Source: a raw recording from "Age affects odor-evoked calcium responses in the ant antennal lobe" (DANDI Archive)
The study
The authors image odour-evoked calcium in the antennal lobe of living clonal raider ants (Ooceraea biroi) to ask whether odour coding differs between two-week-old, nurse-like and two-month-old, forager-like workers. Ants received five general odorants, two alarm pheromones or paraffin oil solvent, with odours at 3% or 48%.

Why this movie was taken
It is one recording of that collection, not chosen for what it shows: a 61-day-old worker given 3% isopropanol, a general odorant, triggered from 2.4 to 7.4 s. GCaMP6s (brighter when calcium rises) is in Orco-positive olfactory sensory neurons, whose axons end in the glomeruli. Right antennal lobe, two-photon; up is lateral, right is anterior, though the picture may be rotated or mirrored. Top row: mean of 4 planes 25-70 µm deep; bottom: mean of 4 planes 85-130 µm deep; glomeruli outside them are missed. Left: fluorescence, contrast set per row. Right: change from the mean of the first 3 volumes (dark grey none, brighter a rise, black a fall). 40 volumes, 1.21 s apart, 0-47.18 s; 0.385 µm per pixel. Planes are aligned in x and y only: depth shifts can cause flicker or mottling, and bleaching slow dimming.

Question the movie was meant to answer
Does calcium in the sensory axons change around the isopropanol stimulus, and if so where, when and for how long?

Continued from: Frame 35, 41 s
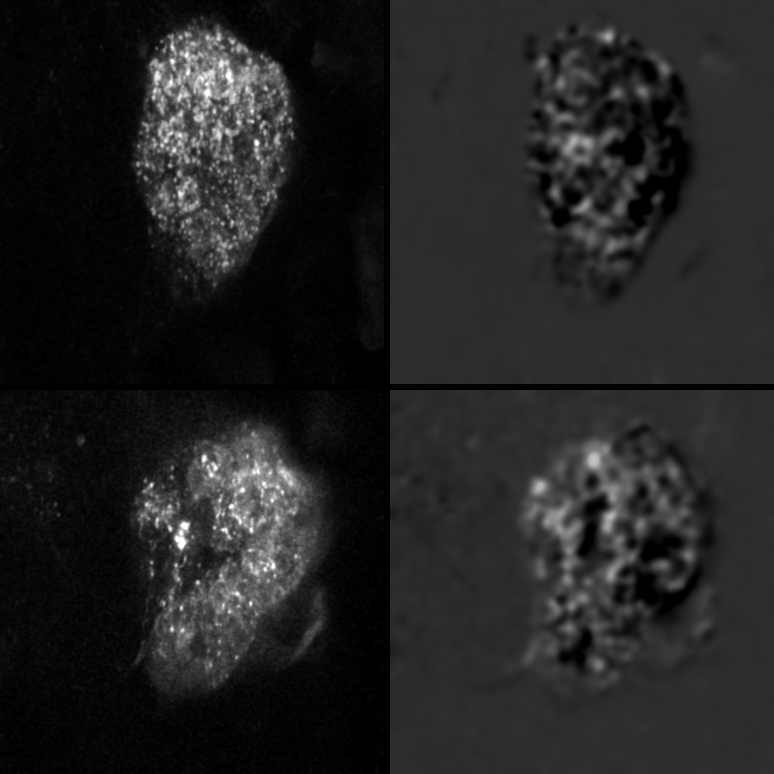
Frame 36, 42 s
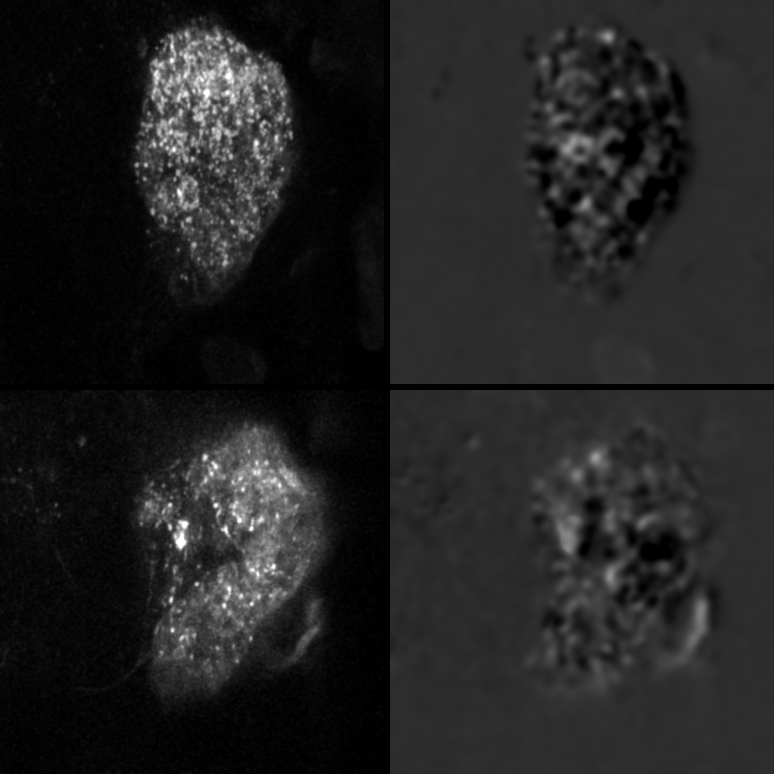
The brain shifts again within one volume, mainly in depth, and no new odour-timed response appears about 35 s after isopropanol ended. The fibre beside the deep lobe returns as a bright curved strand. In the shallow planes, a faint curved outline appears near it and a rounded profile emerges medial to the lobe, perhaps a cell or trachea. Thin axons posterior to the deep lobe also change: the segment sharp along its border at 41 s dims, and another comes into view farther out.

The bright spot on the deep lobe's posterior border disappears with this shift and the lateral one weakens, as swellings leaving the planes would. The rise over the brightest swellings beside the dim core regains its wedge shape but changes little in strength, about 45%, so it does not simply alternate with them; persistent calcium in those terminals remains the better reading. The strong fall along the anterior-medial border fades, but a compact one anterior to the dim core persists, again suggesting uneven deformation.

The shallow lobe's small posterior rise remains. The shallow terminals changed little in this volume, so its survival here is a weak test, and its earlier flicker with depth still favours displacement over spontaneous calcium.

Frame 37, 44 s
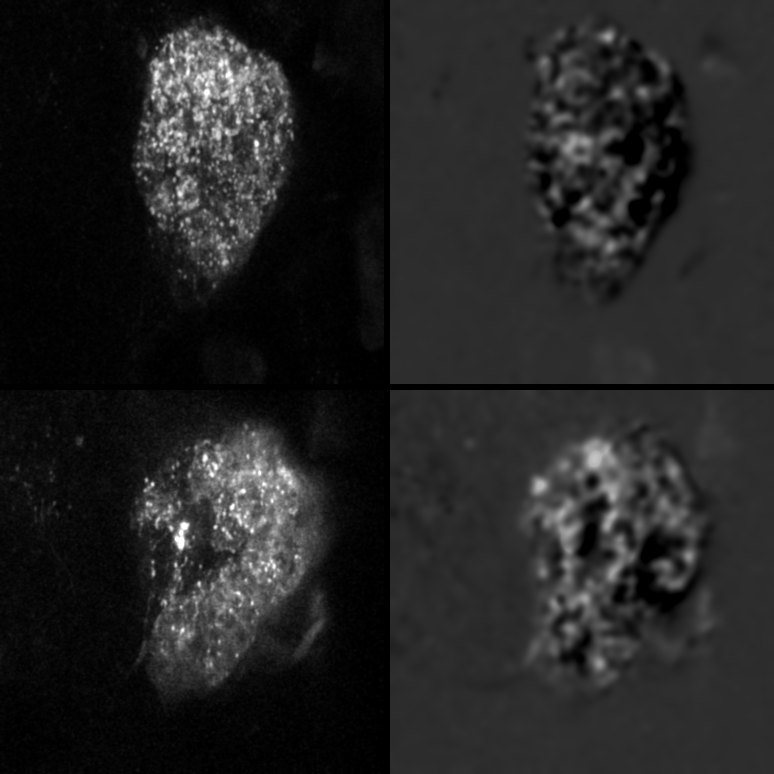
The brain swings back towards the position it held at 41 s, and the change covers much of the lobe at once, about 36 s after isopropanol ended. The fibre beside the deep lobe shrinks from a bright curved strand to a short, straight piece close to its baseline signal, while its faint outline in the shallow planes disappears. Fine axons along the deep lobe's posterior border sharpen again.

The terminals follow this tissue: the posterior border spot returns, the lateral one strengthens, and rises spread over the lateral-posterior half of the deep lobe. This repeats the pattern of 41 s, so swellings re-entering the planes explain these rises better than calcium in many glomeruli. The site beside the dim core loses its wedge outline among them but keeps about the same signal, near 50%, as it has through each recent position. Falls spread along the anterior-medial border around a curved rise, although the fibre is near baseline, so the lobe probably deforms separately from it.

The shallow lobe's small posterior rise persists but stays punctate; a lasting local shift probably sustains it, with spontaneous calcium the weaker alternative.

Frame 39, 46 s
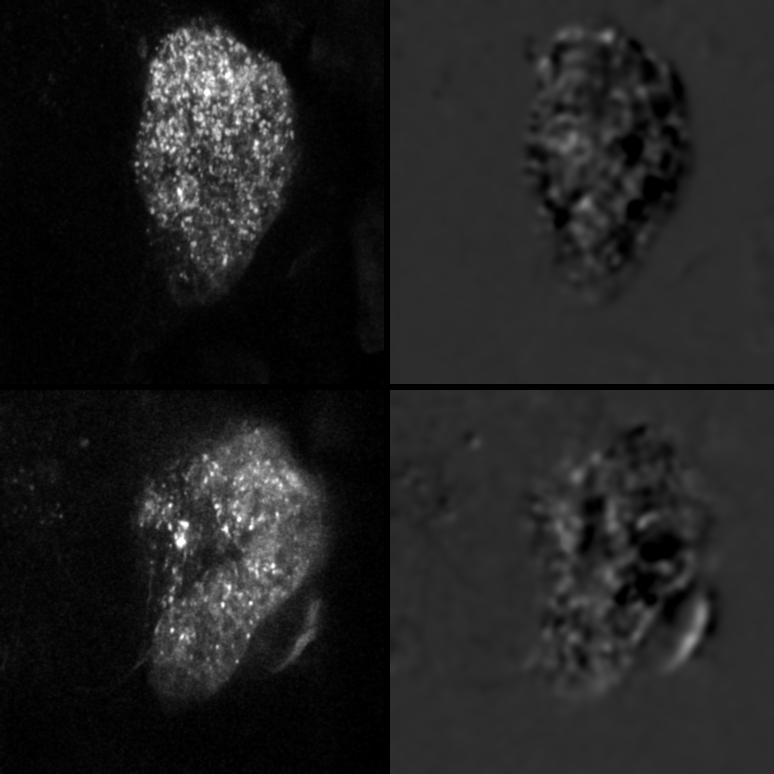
The brain holds its position through 45 s and then shifts again within one volume, mainly in depth; no odour-timed response appears about 39 s after isopropanol ended. The fibre beside the deep lobe returns as a bright curved strand with a dark edge, and a faint outline of it reappears in the shallow planes, much as at 42 s.

The terminals switch with it. The rises on the deep lobe's lateral and posterior borders, strong and steady at 44-45 s, largely vanish together in one volume and in step with the fibre, so bright swellings leaving the planes explain them best. The site beside the dim core also dips, to a little over half its strength, but stays about 27% above baseline: part of its signal depends on position, and part outlasts the shift. The broad anterior-medial fall shrinks to compact falls anterior to the dim core, which persist through both positions and probably reflect lasting local deformation.

The shallow lobe's posterior rise also weakens in this shift, which supports displacement over spontaneous calcium there. A weak response hidden by motion, or in unsampled glomeruli, remains possible.

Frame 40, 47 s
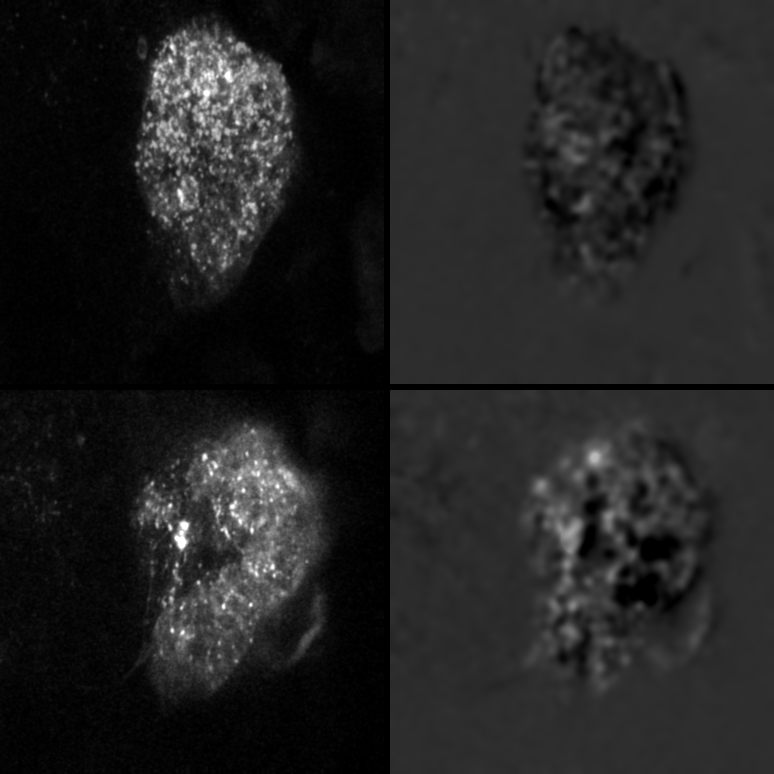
The brain swings back within one volume as the recording ends, about 40 s after isopropanol ended. The fibre beside the deep lobe dims to a faint outline, the ring-shaped structure outside the shallow lobe sharpens, and many shallow falls weaken, all consistent with another depth shift.

Bright spots return on the deep lobe's lateral and posterior borders with this shift. The site beside the dim core also recovers to about 50%, so it has stayed raised in every volume since 31 s and ends the recording without decaying. Prolonged, probably spontaneous calcium in one glomerulus's terminals fits this best, with movement modulating it. The falls anterior to the dim core persist, favouring lasting displacement, although lowered terminal calcium is not excluded.

No glomerulus-sized rise began near the stimulus and decayed in place. Only the fine processes posterior to the lobe did so, from about 5 to 20 s, and it is not known whether they are sensory axons. Either 3% isopropanol recruits few or no sampled glomeruli in this ant, or motion hid a weak response; one trial cannot distinguish these.

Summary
Orco-positive sensory neurons carry odour signals from the antenna to glomeruli in this lobe. When their terminals are excited, calcium enters and GCaMP6s brightens; projection neurons and local interneurons are not expected to be labelled, so within the lobe sensory input is read. At 0 s the terminals are at rest, densely packed in the shallow planes and surrounding a dim core in the deep ones. At 5 s, during isopropanol, fine beaded processes posterior to the lobe brighten in both depth ranges, hold nearly double their resting signal and fade smoothly to rest by about 20 s. The lobe itself shows mostly movement: the brain jolts at 13 s, rebounds within one volume, jolts again at 16 s and then rocks irregularly, and patches on the lateral and posterior borders come and go with it. From 30 s one compact site beside the dim core, about 11 µm across, gains signal to about 60% at 35 s and stays raised through changing brain positions to the end, probably slow calcium in one glomerulus.

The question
In the sampled glomeruli I saw no convincing calcium response to isopropanol: no glomerulus-sized rise began near 2.4-7.4 s and decayed in place. A steady rise of about 30% lasting several seconds should have stood out; one of 10% could be hidden by movement, and unsampled glomeruli remain untested. Outside the glomeruli there was a response in time with the stimulus: the processes posterior to the lobe rose between 3.6 and 4.8 s, one to two and a half seconds after the trigger, and faded over about 15 s. A second isopropanol recording of this ant shows the same rise at the same time. Of two other ants given isopropanol, one shows a smaller rise and one almost none, and ethylpyrazine raised it about four seconds later in this ant. Whether these processes are sensory axons is unknown, and without a solvent trial an air puff or behavioural reaction could be the cause. The late rise beside the dim core began about 23 s after the odour ended, so nothing ties it to isopropanol.

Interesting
First, the beaded processes posterior to the lobe give the movie's clearest response, yet lie outside its glomeruli. They may be sensory axons that run beyond the lobe, as some mosquito Orco neurons from the mouthparts do (PMC5063964), or other neurons carrying the reporter. In honeybees, clean air alone can excite the antennal lobe (PMC8691435), so mechanical input is possible. Tracing them, Orco antibody staining, and randomised solvent and odour trials would separate these.

Second, the site that rises from 30 s coincides with one that ethylpyrazine drove above 100% in another recording of this ant, where it also stayed high to the end. Prolonged calcium in one glomerulus is likely, but spontaneous firing, a lingering odour effect and a slight shift of very bright swellings remain open. Long recordings without odour, with a calcium-insensitive second fluorophore, would test this.

Third, the large movements begin about 6 s after odour offset. They could be spontaneous muscle contractions, haemolymph pumping or a delayed behavioural reaction. I am confident of the movement but not of any link to odour. Filming the antennae and body during the trials would test it.

